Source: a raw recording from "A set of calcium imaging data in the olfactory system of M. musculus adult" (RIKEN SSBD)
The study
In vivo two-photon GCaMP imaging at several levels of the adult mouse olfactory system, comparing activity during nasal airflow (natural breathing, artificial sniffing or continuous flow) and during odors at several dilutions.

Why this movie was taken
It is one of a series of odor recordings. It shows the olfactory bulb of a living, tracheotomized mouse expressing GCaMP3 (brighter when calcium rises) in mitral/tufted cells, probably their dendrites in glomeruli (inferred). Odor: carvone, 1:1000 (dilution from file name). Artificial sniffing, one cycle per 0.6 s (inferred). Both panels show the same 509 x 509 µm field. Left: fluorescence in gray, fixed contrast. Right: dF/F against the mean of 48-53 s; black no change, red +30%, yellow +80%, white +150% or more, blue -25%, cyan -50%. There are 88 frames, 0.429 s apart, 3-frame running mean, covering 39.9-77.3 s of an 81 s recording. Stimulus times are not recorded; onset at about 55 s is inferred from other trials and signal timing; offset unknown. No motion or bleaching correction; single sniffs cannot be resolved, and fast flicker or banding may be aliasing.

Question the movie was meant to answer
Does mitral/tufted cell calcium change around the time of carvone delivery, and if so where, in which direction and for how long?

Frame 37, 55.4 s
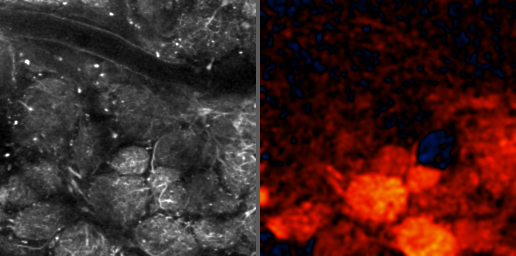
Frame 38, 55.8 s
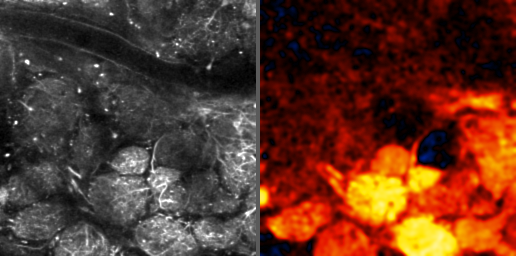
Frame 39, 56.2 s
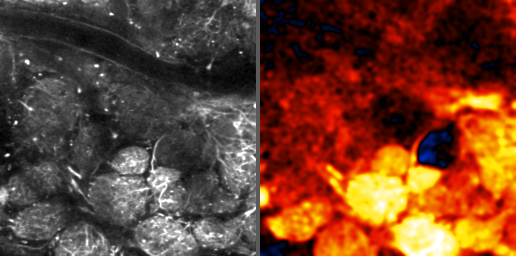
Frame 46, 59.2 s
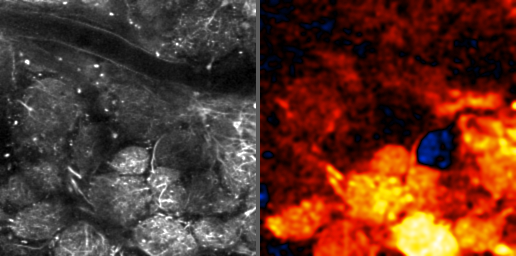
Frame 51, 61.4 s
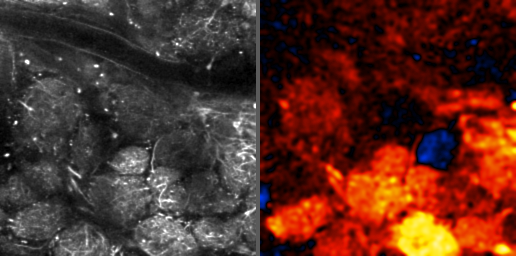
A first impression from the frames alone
One sharply bounded glomerulus is suppressed throughout the carvone response, then rebounds for about 8 s or more. Seen: tuft calcium falls within the same frame in which neighbours rise (55.4 s), reaches about 10% below baseline, returns near baseline at 67.8 s, then goes above it from 69.1 s. The rebound does not decay smoothly: it weakens near 76 s and is strongest in the last frame (77.3 s). The same glomerulus drifted most clearly before odor, so carvone may remove ongoing airflow-driven activity. Known: odor can suppress mitral/tufted output through interneurons or through reduced sensory input. Inference: a rebound this long and uneven fits restored or enhanced airflow drive better than a single post-inhibitory burst. The notes report the same sequence in two repeat trials, which are not shown here.

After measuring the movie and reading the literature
Odor silences one sniff-driven glomerulus, which then rebounds
In all three carvone trials of one imaged field, a single sharply bounded glomerulus that had been pulsing at the rate expected from the artificial sniffs went quiet while its neighbours lit up, and after the odor it became brighter and pulsed more strongly than before until the excerpt ended about 8 seconds later.

The tests that would settle the cause (air-only and sniff-off trials, a sniff trace, sensory-terminal imaging) are not available. What follows is one glomerulus in one field, seen in 3 of 3 trials.

Mitral and tufted cells can be active in clean air because sniffing drives some glomeruli. Here, as carvone arrives, a glomerulus about 73 um across dims while its close neighbours brighten by 85-190%. Its core falls by 14-19%, measured with an outline drawn on a different trial for two of the three. That is an underestimate, because neighbour light leaks in; an assumed correction gives 26-40% early on. The border changes sign within about 8 um. Elsewhere, almost no part of the field falls.

After the odor, near 68 s, the glomerulus recovers and then sits 11-15% above baseline at 72-75 s, staying level to the excerpt's end. The described dip near 76 s and last-frame peak are not reliable. Two other areas also stay bright after odor, but neither was suppressed first.

The new evidence is a ripple. A 0.6 s sniff sampled every 0.4295 s should appear as a slow 0.66 Hz wave, and it does, in this glomerulus and some neighbours but not in a vessel. During carvone this glomerulus's ripple falls to 0.53-0.54 of its earlier size; none of 41-43 rippling control tiles falls as far. Afterwards it is 1.4-1.5 times its earlier size, more than any control tile, though narrowly in two trials. Relative to its raised brightness the gain is only 1.25-1.34.

Processing cannot easily explain this. The 3-frame mean blurs onset and keeps 19% of the ripple, but it treats all tiles and periods alike. The reference window and colour scale do not enter the ripple measure. Excerpting hides the end of the rebound. Focus change in depth cannot be excluded outright, but lateral shift is at most 0.2 pixel.

So the first reader's inference, that odor removes ongoing drive which later returns enhanced, is partly supported. That the drive is sniffing is inferred from frequency; whether it is mechanical airflow or trace odor is untested. Less sensory input and lateral inhibition remain close. Published paired imaging leans to the first; suppression scaling with excitation fits the second. Disinhibition by undershooting neighbours is only partly disfavoured, since one neighbour's undershoot lasts as long.

Odor-suppressed glomeruli are well known, nearest in PMC11908152. The plateau rebound with regained sniff locking was not found in the passages read, but the source paper was unavailable and important work was seen only as citations.

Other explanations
1. Lateral inhibition by active neighbours, then release (about 40% as cause of the suppression). For: same episode, neighbours at +85-190% at 56-58 s; suppression scales with excitation in print (PMC11908152). Against: no direct test; other imaging gives it little support.
2. Rebound as disinhibition during the neighbours' undershoot (about 25%). For: bottom glomerulus -22 to -25% at 69-71 s, still -8 to -11% at 75.5-77 s. Against: bright, coiled and big regions are near zero by 73-75 s (within about 4%) while the rebound stays level.
3. Intrinsic rebound burst after inhibition (about 10%). Against: no decay over 8 s and stronger ripple.
4. Receptor neurons recovering from adaptation or inhibition, or residual odor becoming excitatory at low concentration (about 25%). Fits a plateau; untested.
5. Focus, motion, bleaching or drift (about 3%). Against: shift at most 0.2 px, displacement term too small, flat baseline, no matching change in other tiles, 3/3 trials. For: z cannot be measured, and a small lateral shift begins with the odor and persists.
6. Light leak or unknown detector offset (below 2% as cause). Leak hides suppression; offset only rescales percentages.
(Probabilities in 2-4 concern the rebound; the remaining 40% is simple restoration of sniff drive with some gain change.)

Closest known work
Nearest: PMC11908152 (opened, passages and one long section): awake-mouse two-photon imaging of M/T glomeruli, 125 of 915 categorised cases (14%) suppressed while others are excited, scaling with excitation. Same: glomerulus-bounded odor suppression. Differs: awake, GCaMP6f, no carvone. Left as possibly new: the 8 s plateau rebound and the loss and regain of sniff-locked modulation, neither seen in the passages read.
PMC8059884 (opened, passages): glutamate plus calcium imaging; suppressive calcium components in 1.8% (anesthetized) and 21% (awake) of glomerulus-odor pairs, often with reduced glutamate; receptor-level inhibition is one cause it proposes. Same: suppression type. Differs: no such rebound in the passages read.
PMC6597857 (opened, passages): artificial inhalation; suppressive inhalation-linked responses are rare, and clean air alone can excite or suppress.
PMC13116878 (opened, passages): glomerulus-specific basal activity driven partly by airflow; no odor rebound in the passages read.
PMC7335155 (opened, passages): antagonism between odors in sensory neurons (mixtures).
PMC3610170, PMC4585128 (opened, passages): M/T odor dynamics and habituation; nothing matching in the passages read.
Inagaki 2020 (inhibition of sensory neurons) and Economo 2016 (selective glomerular inhibition): seen only as citations, not opened; either could narrow the novelty.

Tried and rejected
Motion: registration and displacement regression. Saturation: none in the ROI; up to 6% of pixels in the coiled region during odor, which could blunt that neighbour's ripple. Laser or gain modulation as the ripple: vessel shows no 0.66 Hz peak and glomeruli differ in amplitude and phase. General change of ripple with time: matched windows and 41-43 control tiles. 'Drifts most before odor' and 'strongest in last frame': rejected. The late top-right rise is a separate event with variable timing. Not possible: z movement, last 4 s of the recording, raw unaveraged frames, air-only trials. Two last searches were refused.

